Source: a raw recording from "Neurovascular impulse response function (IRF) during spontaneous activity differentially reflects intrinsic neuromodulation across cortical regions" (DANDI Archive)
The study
The authors use widefield imaging of dorsal cortex in awake, head-fixed mice to ask how spontaneous neuronal activity, blood signals and neuromodulator release relate, while pupil size, whisking and body movement track arousal.

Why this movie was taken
It is one of many resting-state recordings across mice, not chosen for its content and possibly uneventful. The female Thy1-jRGECO1a mouse, with EEG electrodes, has cranial windows over both hemispheres; no stimulus is given. Three panels show the same field, anterior up: left, jRGECO1a (population neuronal calcium); middle, GRAB-NE (norepinephrine); right, total haemoglobin from reflectance (blood volume). Brighter is more and darker is less, relative to each pixel's clip median, so absolute levels are not shown. Grey lines divide the panels; black lies outside the exposed cortex. The clip is 54 s of a 10-min recording: 181 frames, 0.3 s apart; in the middle and right panels alternate frames are interpolated. Fluorescence was corrected for haemoglobin absorption, but vessel artefacts can remain; motion and bleaching were not corrected. Single cells are not resolved. No scale; the picture may be rotated or mirrored.

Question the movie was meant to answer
How do cortical calcium, norepinephrine and blood volume vary in space and time during spontaneous activity, and does their relation depend on arousal?

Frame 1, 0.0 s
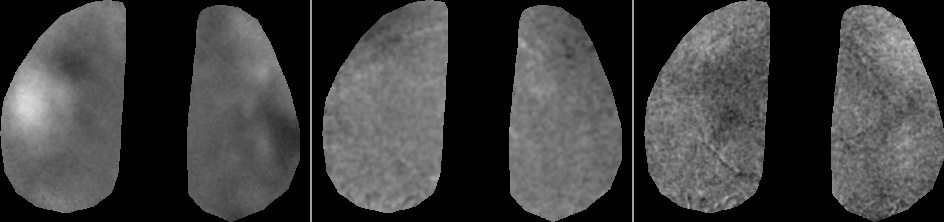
The dorsal cortex of this awake mouse is a sheet of excitatory neurons whose pooled calcium jRGECO1a reports. Locus coeruleus axons supply it with norepinephrine, read by GRAB-NE, and its pial and penetrating vessels set the total haemoglobin signal. In other work, local activity dilates arterioles, so blood volume rises about a second or two after calcium. Norepinephrine released with arousal changes neuronal excitability and can constrict vessels, so blood volume should reflect both local firing and a brain-wide modulatory signal. With no stimulus, the recording asks how these three vary together and whether arousal changes their coupling.

At this moment, neurons in the lateral cortex of one hemisphere, probably somatosensory, are firing together: calcium is well above its median there, with a small patch of low calcium just anteromedial to it. The opposite hemisphere lacks a matching focus and is low at its lateral edge, so this activity is local and not bilaterally synchronised. Norepinephrine sits near its median almost everywhere, slightly lower anteriorly, giving no sign of a large arousal-related release. Blood volume is mildly low medially in the active hemisphere and higher anterolaterally in the other. It does not mirror the calcium focus, perhaps because the vascular response has yet to develop or because it still reflects earlier activity.

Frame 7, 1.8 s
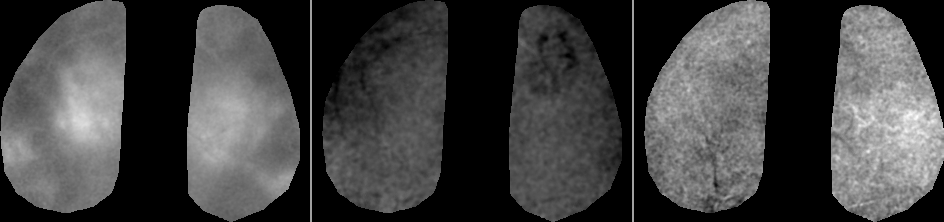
Spontaneous activity passes from lateral to medial cortex and becomes bilateral within two seconds. The first lateral population re-intensifies more anteriorly at 0.6 s, then falls below its median by 1.2 s. The opposite lateral cortex peaks at about 0.9 s, so the earlier "not bilaterally synchronised" holds only for that instant: the hemispheres were offset, perhaps through callosal or shared thalamic drive. From 1.2 s, calcium builds over medial and central cortex on both sides, while the initially active lateral region stays low, suggesting a switch between networks rather than a uniform rise.

Blood volume rises broadly by 1.8 s, most in the posterolateral cortex of the second hemisphere, about a second after its calcium peak. That fits neurovascular coupling, but the spread suggests a wider vascular influence too. GRAB-NE drops everywhere at the same moment. Norepinephrine may be falling, but vessel-shaped dark patches and the single measured low sample make residual haemoglobin absorption or motion equally plausible.

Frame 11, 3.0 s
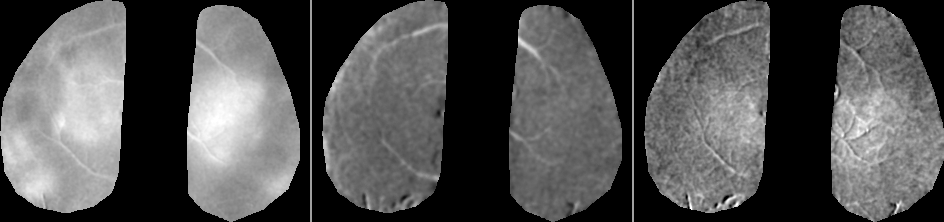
Arousal probably lifts the whole cortex at once, with medial and central neurons leading. At 2.4 s calcium jumps within 0.3 s in every region of both hemispheres and stays up: medial cortex reaches about 9% above its median, while even the relatively low lateral bands gain roughly 2-4%. The mouse is moving (recorded body movement averages 5.0 mV from 2 to 4 s, against a recording median of 1.2) and its pupil is wide, so a brain-wide drive, stronger on medial networks, fits better than selective recruitment alone. Shared thalamic or callosal drive may align the two sides.

Branching surface vessels in the second hemisphere gain blood volume most clearly at 2.1-2.4 s. By 3.0 s the rise is concentrated medially on both sides as anterior cortex falls. About a second behind the medial calcium build-up, this pattern fits local arteriolar dilation.

GRAB-NE is still low at 2.4 s and recovers to its median by 3.0 s. Noradrenergic axons track movement and pupil in other work [PMC10238096], but a clear release is not yet visible. Sharp vessel lines and paired bright-dark edges indicate brain motion, which makes the earlier dip less convincing as a real fall.

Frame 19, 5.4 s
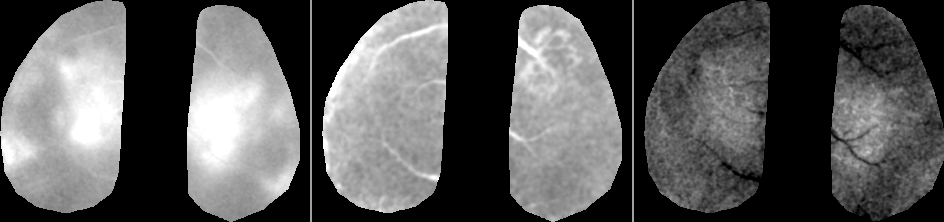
The aroused state persists: neurons across the whole cortex stay active while norepinephrine probably climbs. Medial calcium is highest, fluctuating between about 7 and 11% above its median; it peaks at 4.2 s, eases by 5.1 s and strengthens at 5.4 s, when the first hemisphere's focus has moved posteriorly. Lateral, anterior and posterior regions also remain about 2-7% up, so medial recruitment rides on a general elevation.

GRAB-NE has risen with ups and downs since its low near 2 s, reaching nearly 3% above its median in both hemispheres at 5.4 s. A diffuse rise between vessels, during movement and with a wide pupil, fits locus coeruleus release. The brightest lines and lateral rim are less trustworthy, because several bright vessels in GRAB-NE are dark in the haemoglobin signal, suggesting residual absorption error.

Blood volume sinks anteriorly, laterally and in large surface vessels, while medial tissue subsides from its early rise only to about its median. Local activity may be sustaining medial dilation against a wider constriction. The anterior fall between 2.4 and 3.0 s coincides with the start of the GRAB-NE climb, so a norepinephrine contribution cannot be excluded from timing.

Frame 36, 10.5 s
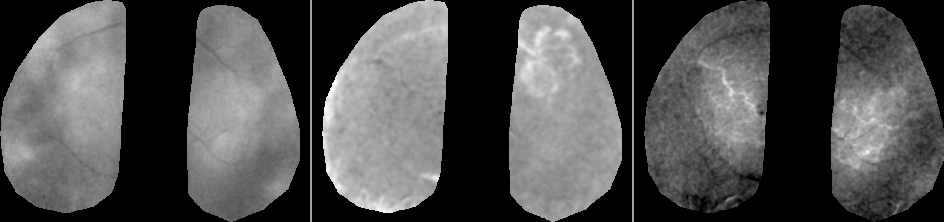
Norepinephrine reaches its highest level so far while the aroused cortex stays active throughout. Calcium waxes and wanes but never returns to its median: it eases to about 4% above it across both hemispheres at 7.5-7.8 s, then recovers to about 6-7% by 8.4-9.9 s, with medial cortex near 10% and the first hemisphere somewhat stronger. By 10.5 s it has dropped to about 3%.

GRAB-NE holds about 2-3% above its median from 6.6 to 8.4 s, dips at 9.0 s and peaks near 4% at 9.6 s, as recorded body movement averages its highest value, 6.7 mV, with the pupil still wide at 65%. It is falling but still raised at 10.5 s. This agreement with behaviour makes real release likely, as noradrenergic axons track both in other work [PMC10238096].

Blood volume collapses as GRAB-NE peaks, to about 1.1-1.5 µM below its median at 9.6 s, so norepinephrine-driven constriction is plausible. Vessels in inverse contrast show that some absorption error is mixed in. By 10.5 s blood has risen again medially on both sides, with fine branching vessels, probably dilating arterioles, standing out about a second after the medial peak.

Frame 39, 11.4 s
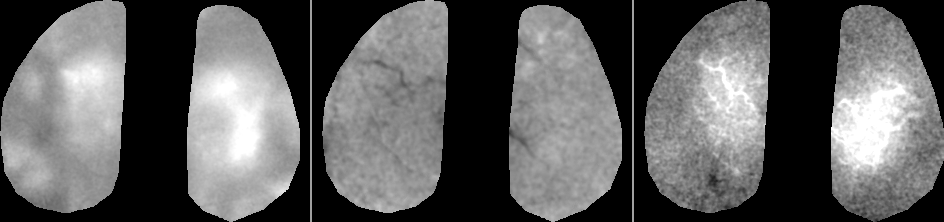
The medial network renews its firing within the aroused state, peaking in the two hemispheres in turn, while norepinephrine subsides and blood floods the medial cortex. Calcium flares in anteromedial cortex on one side at 10.8 s and weakens there by 11.4 s, as a strong band extends posteriorly through central cortex on the other. This offset of about half a second suggests callosal relay or staggered thalamic drive.

Medial blood volume is already climbing on both sides by 10.8 s, before the second hemisphere's calcium peak, so the strong firing up to 9.9 s is the likelier local driver. Branching vessels gain most and slightly earlier; by 11.4 s the surrounding tissue has filled too, as expected if feeding arterioles dilate and capillaries then receive more blood. The first hemisphere gains somewhat less.

GRAB-NE has fallen from its 9.6 s peak to just under 2% above its median and then levels off. Release of a norepinephrine constriction could therefore add to the refilling. Its dark lines match blood-filled arterioles, suggesting residual absorption, yet the large tissue blood rise leaves no matching dark patch, so between-vessel signal remains more trustworthy.

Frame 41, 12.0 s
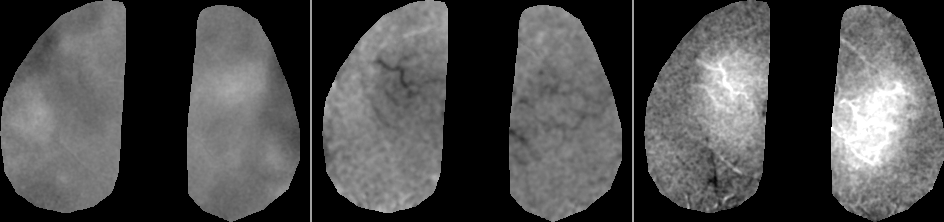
The whole aroused episode of cortical firing ends, almost simultaneously in both hemispheres, as the animal stops moving. The strong central band of calcium loses most of its excess over 0.6 s, and average calcium falls from about 5% above its median at 11.4 s to under 2% at 12.0 s; only a weak anteromedial patch remains on the second side. Recorded body movement drops from 4.7 mV in the 10-12 s average to 1.7 in the next, and the pupil has narrowed from 65 to about 50%, so withdrawal of an arousal-linked drive is a likely cause. Neurons in the opposite lateral cortex stay mildly active.

Blood volume outlasts the firing: the second hemisphere stays strongly filled, and the first keeps a smaller, more diffuse anteromedial patch around its branching arteriole. A vascular delay of a second or more explains this.

GRAB-NE keeps declining, to about 1% above its median. It dims most around that arteriole and more diffusely across central cortex on the other side, overlying blood-filled tissue, so absorption may exaggerate the fall locally; a general decline as movement stops is also plausible.

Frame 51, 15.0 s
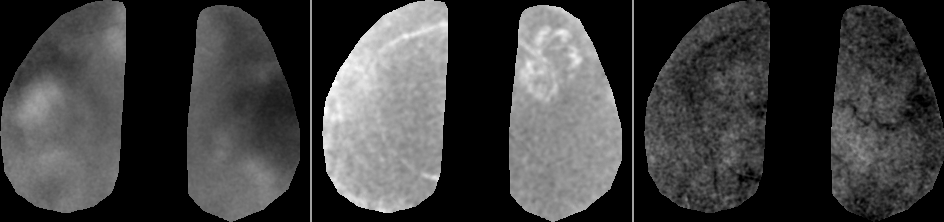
The vessels abruptly give back the blood they gained, as calcium activity moves out of the medial network. Central blood volume dips at 12.6 s and refills by 13.2-13.8 s, most strongly in the second hemisphere, then falls below its median across both by 15.0 s. At 14.4 s one arteriolar branch there is already low while more posterior vessels look full, but displaced edges at the cortical rim suggest motion at that moment, so branch-specific timing is uncertain. The loss is too fast for a slow vascular recovery; its breadth suggests a systemic influence as well as fading local drive.

Calcium falls slightly below its median by 12.9 s and is nearly uniform at 13.5 s. Posterolateral populations on both sides then activate at 14.1 s, anterolateral and lateral ones at 14.7 s, but by 15.0 s the main focus is lateral in the first hemisphere alone.

GRAB-NE climbs from its median at 13.8 s to about 2.5% above it at 15.0 s, exactly as blood falls, making norepinephrine-driven constriction plausible. The emptied central arterioles show no matching bright lines, which favours some real release. However, an anterior vessel-like tangle brightens whenever blood volume dips, so residual absorption remains a concern.

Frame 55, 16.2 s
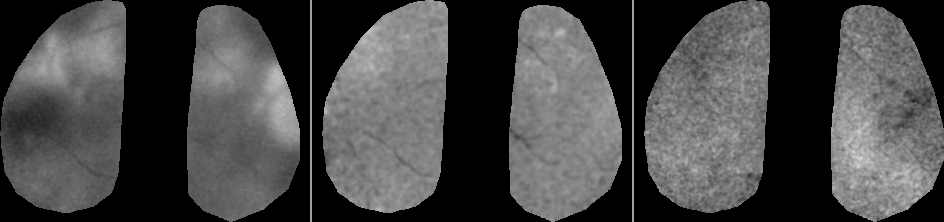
Cortical neurons fall briefly quiet, then fire in a wave that recruits the lateral cortex of both hemispheres. In the first hemisphere the lateral focus fades at 15.3 s. By 15.6 s calcium is low across most of both hemispheres, deepest anterolaterally. The first lateral population then flares at 15.9 s and drops below its median by 16.2 s, as activity shifts to anterior cortex. The opposite lateral edge starts brightening by 15.6 s and is strongest at 16.2 s. This resembles the opening seconds, suggesting a recurring sequence, perhaps rebound excitation carried by callosal or thalamic drive.

Blood volume recovers on both sides, most in medial and posterior cortex of the second hemisphere. Its lateral patch stays low where neurons were quiet a second earlier, so vessels there have probably not yet answered the new firing.

GRAB-NE eases as blood returns but stays raised, about 1.8% above its median at 15.6 s and 1.3% at 16.2 s. Blood is back near its median by then, so the remaining elevation is not simply a mirror of blood volume, which leaves some real release plausible. Sharp vessel lines in all three signals suggest brain motion, which may exaggerate the calcium dip.

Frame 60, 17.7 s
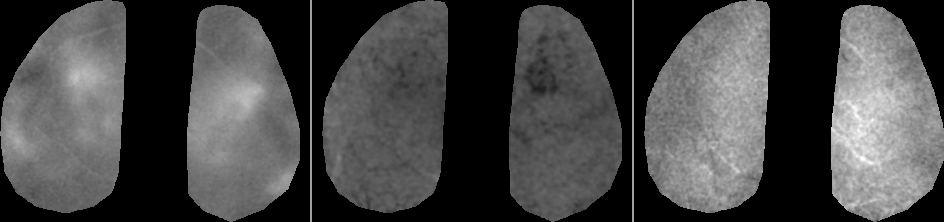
Cortical activity completes the sequence seen at the opening: lateral populations fall silent, then medial networks fire on both sides. The second hemisphere's lateral focus collapses by 16.5 s, while the first keeps only a narrow oblique band beside its deepening low. By 16.8 s lateral calcium is low bilaterally, probably reflecting recruited inhibition or lost excitatory drive. Small foci flicker at 17.1 s, then anteromedial and central populations activate almost together at 17.7 s.

Blood volume climbs sharply between 16.8 and 17.4 s, especially around branching vessels in the second hemisphere's medial cortex. This precedes the new medial calcium peak, so that bout cannot have started it. The earlier lateral wave fits the delay but not the location, suggesting widespread dilation.

GRAB-NE falls across both hemispheres as blood rises. Norepinephrine withdrawal could relax vessels, but the anterior tangle that brightened during blood loss now darkens, favouring residual absorption there. The most blood-filled branches lack equally dark counterparts, so some real fall remains possible.

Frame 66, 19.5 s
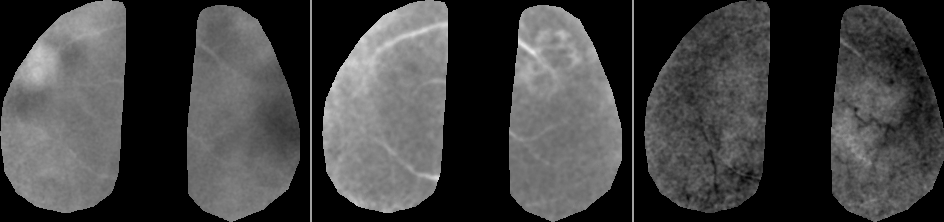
Activity spreads out of the medial network into a mild cortex-wide rise, and the vessels then give up blood across both hemispheres. Medial calcium stays 2-4% up until about 18.3 s, when posterolateral populations on both sides peak. By 18.9-19.2 s nearly every region is raised by about 2-3% with little contrast. At 19.5 s an anterolateral population fires in the first hemisphere beside smaller lows, while the opposite lateral cortex falls low.

Blood volume holds at its high level from 18.0 to 18.6 s, then falls by nearly 1 µM by 19.2 s. The second hemisphere's branching arteriole and its surrounding tissue lose blood over the same interval; by 19.5 s the arteriole is the more sharply depleted, so it swings further rather than demonstrably earlier.

GRAB-NE rises broadly by about 1.5% over that interval, so norepinephrine could help initiate the loss, although blood and sensor are sampled only every 0.6 s. The anterior tangle brightens again, favouring residual absorption there. Similar GRAB-NE rises near 5.4, 9.6 and 15.0 s suggest a slow rhythm, in vasomotion or arousal.

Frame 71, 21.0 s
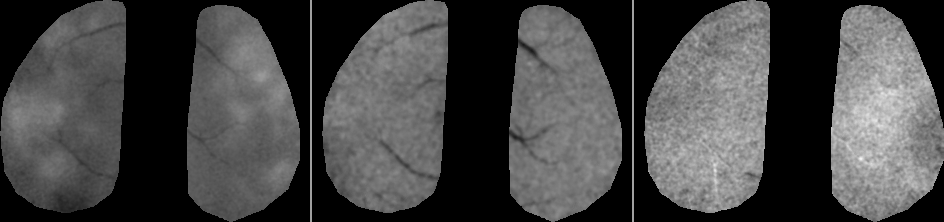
The vessels reach the bottom of their cycle and refill abruptly, while cortical firing again passes from lateral to central populations. The first hemisphere's anterolateral focus persists to 19.8 s, then weakens as the opposite lateral edge brightens at 20.1 s. By 20.4 s lateral cortex is low on both sides and central neurons fire bilaterally, more strongly in the second hemisphere. By 21.0 s activity has broken into scattered patches, a third pass of the lateral-to-central sequence.

Blood volume stays depleted through 20.4 s, then rises by about 1.5-2 µM across both hemispheres by 21.0 s, erasing the emptied arteriole. Central firing leads by only about 0.6 s, so it probably did not drive so wide a rise alone. The second hemisphere's lateral cortex remains less filled than its centre, but it began lower and gains as much, so local demand need not explain the difference. Displaced vessel edges at 20.4 s and a brief rise in recorded body movement fit an arousal-linked influence.

GRAB-NE falls during the same refill, its vessels turning dark, so norepinephrine withdrawal and residual absorption remain inseparable.

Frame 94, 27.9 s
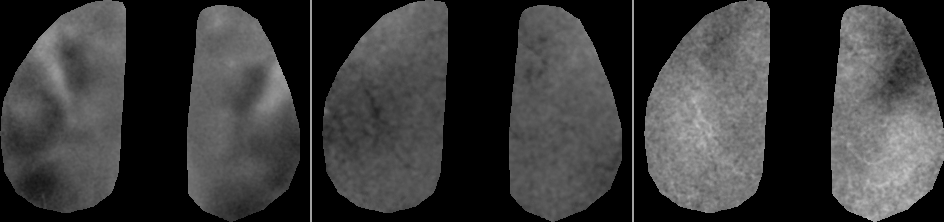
Lateral populations now dominate cortical firing on both sides, and the vessels settle from a wide swing into a map of that activity. Blood volume collapses across both hemispheres between 22.2 and 23.4 s, about three seconds after the last trough, as GRAB-NE rises slightly. Recorded body movement is back near baseline and the pupil is still narrowing, so a strong arousal pulse is unlikely; the bright lateral rim and anterior tangle also point to residual absorption.

Near-mirror anterolateral foci flare at 23.1 s and vanish by 23.4 s. Calcium then builds laterally on both sides by 25.5 s beside deep lows. By 27.9 s near-mirror oblique bands remain between quiet areas, perhaps held apart by inhibition.

Blood refills the second hemisphere's posterolateral cortex about two seconds after its firing, and the first's central-lateral cortex about a second after its 26.7 s activity. The second's quiet anterolateral cortex stays depleted, as local coupling predicts.

GRAB-NE declines gradually to 27.9 s. Its darkest patch overlies refilled tissue, but equally filled posterolateral tissue lacks one, so norepinephrine may genuinely be falling as calcium contrast grows.

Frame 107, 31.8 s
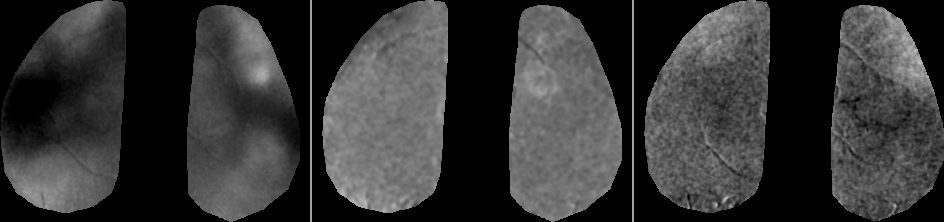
Anterolateral neurons now fire strongly on both sides, and their blood supply partly escapes another widespread vascular constriction. The first hemisphere's anterolateral focus appears by 30.0 s; its counterpart strengthens at 30.6 s. Both are intense at 31.2 s while calcium falls across much of central cortex. By 31.8 s the first has faded and its lateral cortex is deeply quiet; the second persists, with renewed posterolateral firing.

Blood volume rises broadly by 30.0 s, then collapses on both sides between 30.6 and 31.2 s, leaving branching vessels sharply depleted. Calcium loss is nearly simultaneous, too late to explain it through the usual one-to-two-second coupling. By 31.8 s blood is high only in the second hemisphere's anterolateral cortex, matching its earlier firing, so local dilation probably opposes constriction there.

GRAB-NE dips at 30.0 s and rises as blood collapses. The anterior tangle again reverses, indicating residual absorption, but the blood-filled anterolateral tissue has no matching dark patch, favouring some real release. The eight-second gap since the last collapse weakens the four-second rhythm.

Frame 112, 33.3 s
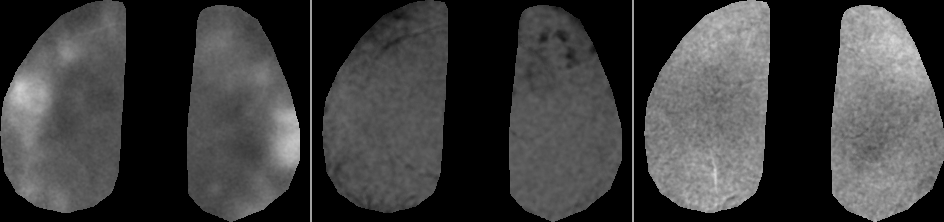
Lateral neurons on both sides now switch between silence and firing together, while blood returns to the cortex from the front. Both lateral populations, low at 31.8 s, flare at 32.1 s, lose that excess by 32.4 s, stay low through 33.0 s and flare again at 33.3 s. Two synchronous bursts 1.2 s apart, separated by a quiet phase, suggest a slow up-and-down oscillation shared through callosal or thalamic drive, perhaps during low arousal.

Blood volume rises first in anterolateral cortex of both hemispheres, about a second after the first's 31.2 s firing, as local coupling predicts. By 33.3 s nearly all tissue has refilled, including the second hemisphere's depleted arterioles; its central cortex lags. That spread is wider than recent firing, so constriction is probably also lifting.

GRAB-NE falls as blood returns. The anterior tangle darkens again, indicating absorption, but central tissue dims despite modest refilling, favouring some real norepinephrine decline.

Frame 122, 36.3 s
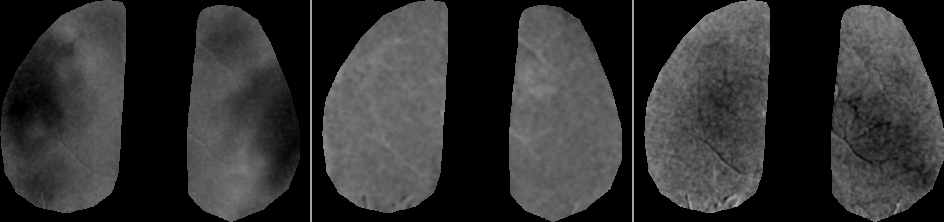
The lateral populations keep swinging between silence and firing on both sides, while vessels lose blood again from central cortex. Both lateral areas fall quiet by 33.9-34.2 s. An anterolateral focus fires in the first hemisphere at 35.1 s; by 35.4 s the second's lateral cortex and a more anterior focus in the first are active. Activity is mildly raised on both sides at 36.0 s, and both lateral areas are deeply low 0.3 s later. The rebound comes about two seconds after the last burst and differs in place between sides, so the 1.2 s interval was not a steady rhythm.

Blood volume dips centrally at 34.2 s and refills by 34.8 s, a reversal so brief, with displaced vessel edges, that pulsation or small brain movement may contribute, although recorded body movement is at baseline. The loss from 35.4 s builds progressively in tissue and branching arterioles together, with arterioles falling further. Lateral firing at 35.4 s brings no clear local refill yet.

GRAB-NE mirrors each blood swing, including the brief one, so residual absorption may contribute. Its final rise extends beyond the depleted centre, however, so some norepinephrine release remains possible.

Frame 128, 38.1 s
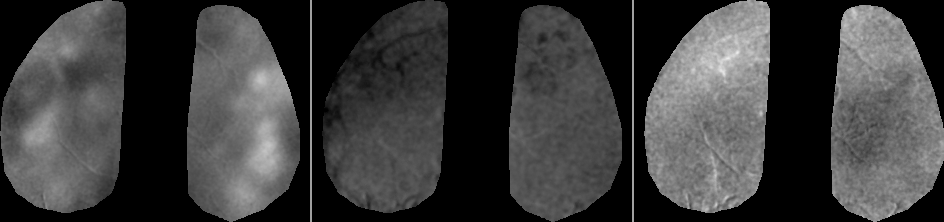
Neurons in the first hemisphere pass firing through a rapid local sequence, and blood volume then peaks where that firing was strongest. A lateral focus appears at 36.6 s, anteromedial cortex flares at 36.9 s, and an oblique band links anteromedial and lateral populations at 37.2 s. Lateral neurons fall quiet by 37.5 s, then fire again in shifting patches. The opposite hemisphere shows mainly a small posterolateral edge focus until several lateral populations activate at 38.1 s, so the lateral rhythm is only loosely shared, perhaps through callosal or thalamic drive.

Both hemispheres begin refilling by 36.9 s, too soon for this firing to be the cause. The anteromedial peak at 37.8–38.1 s, however, follows the local calcium flare by about a second, as neurovascular coupling predicts, while the second hemisphere's central cortex loses blood again.

GRAB-NE falls broadly. Its deepest loss, with vessel-like lines, overlies the blood-filled anterior tissue, favouring residual absorption. It also stays low where blood is falling, leaving some real norepinephrine decline plausible.

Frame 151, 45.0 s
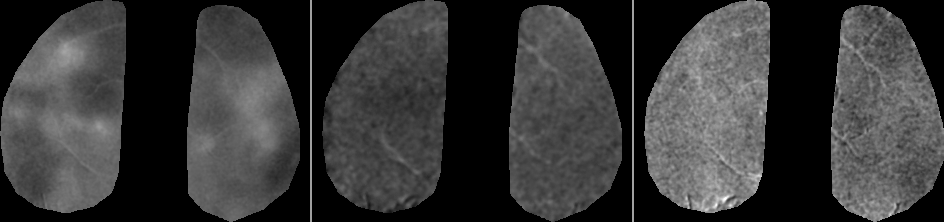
The lateral populations of both hemispheres fire in the strongest shared burst yet, and a few seconds later the whole cortex falls silent and rebounds. At 39.3 s the burst peaks about 10% above the median beside deep anterolateral lows on both sides, perhaps through lateral inhibition. It has collapsed by 40.5 s, leaving broad quiet at 41.4 s. Near-mirror anterolateral foci fire at 42.6 s, calcium then drops across nearly all regions at 42.9 s, and lateral populations on both sides burst again at 43.2 s, shifting to central cortex by 43.5 s. Such alternation suggests slow up-and-down states; the narrow pupil (about 30%) and stillness recorded here fit low arousal.

The large burst earns only a weak blood response, about 0.2-0.5 µM above each hemisphere's mean a second later, so calcium amplitude alone does not set blood volume. Central depletion is deepest at 42.0 s and already reversing at 42.6 s, before the second burst, so that burst did not start the refill.

GRAB-NE creeps up to its median by 42.6 s, then falls about 2% by 43.2 s. Blood rises by only about 0.3 µM then, which seems too little for simple absorption. At 45.0 s several vessels are bright in both GRAB-NE and haemoglobin; motion is likelier there.

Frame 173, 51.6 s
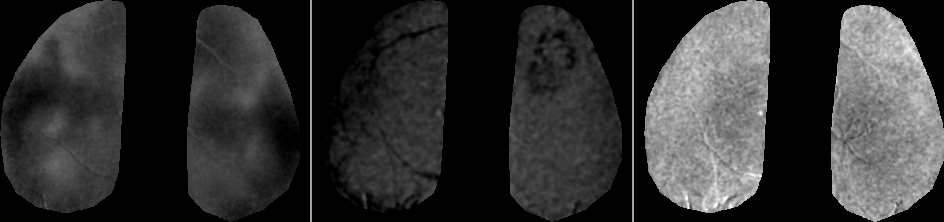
Lateral neurons burst out of silence and fall silent again, and blood fills first where they fired. Both lateral populations are low at 46.2 s while central cortex is active. The first hemisphere's lateral cortex flares at 46.5 s to about 11% above its median, the second's follows more weakly and strengthens at 46.8 s as posterior cortex goes quiet, and anteromedial cortex joins by 47.1 s. At 47.7 s calcium is deeply low across most of both hemispheres. Firing then persists along the anterior margin to 49.5 s beside a lateral low; by 51.6 s only weak patches remain.

Lateral blood volume peaks on both sides at 47.4 s, about a second after the burst, as local coupling predicts; the second hemisphere's lateral edge had begun to fill earlier. Anterior filling at 49.2-49.8 s, strongest in the second hemisphere, likewise follows anterior firing by about one to two seconds. Central tissue and its arterioles empty on both sides by 50.4 s, then return to about their median by 51.6 s.

GRAB-NE falls rather than rises at that collapse, so norepinephrine release is not needed for every central loss. It falls about 2% during refilling. The dark anterior tangle suggests absorption, but equal dimming over the second hemisphere's least-filled centre favours some real decline.

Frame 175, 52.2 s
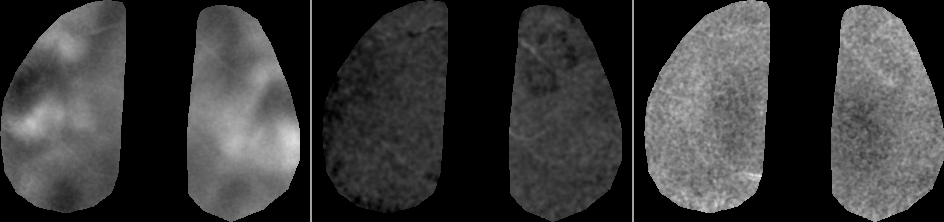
Lateral neurons of both hemispheres break their silence almost together, and within 0.3 s the burst moves posteriorly, spreading medially in the second hemisphere. Both lateral areas are deeply low at 51.6 s and hold strong foci at 51.9 s. By 52.2 s the first hemisphere's firing has shifted posterolaterally beside a new anterolateral low. The second's focus has given way to flanking activity at the lateral edge and in central cortex, also with an anterolateral low. This repeats the earlier silence-to-burst switching, probably rebound excitation shared through callosal or thalamic drive, with recruited inhibition behind it.

Blood volume has had too little time to answer. It falls again by about 0.4 µM across both hemispheres after the 51.6 s refill, leaving central tissue at or slightly below its median as arteriolar contrast fades.

GRAB-NE between vessels barely changes, so this burst accompanies no clear norepinephrine release. In the first hemisphere, dark GRAB-NE vessels fade as posterior vessels lose excess blood, consistent with residual absorption.

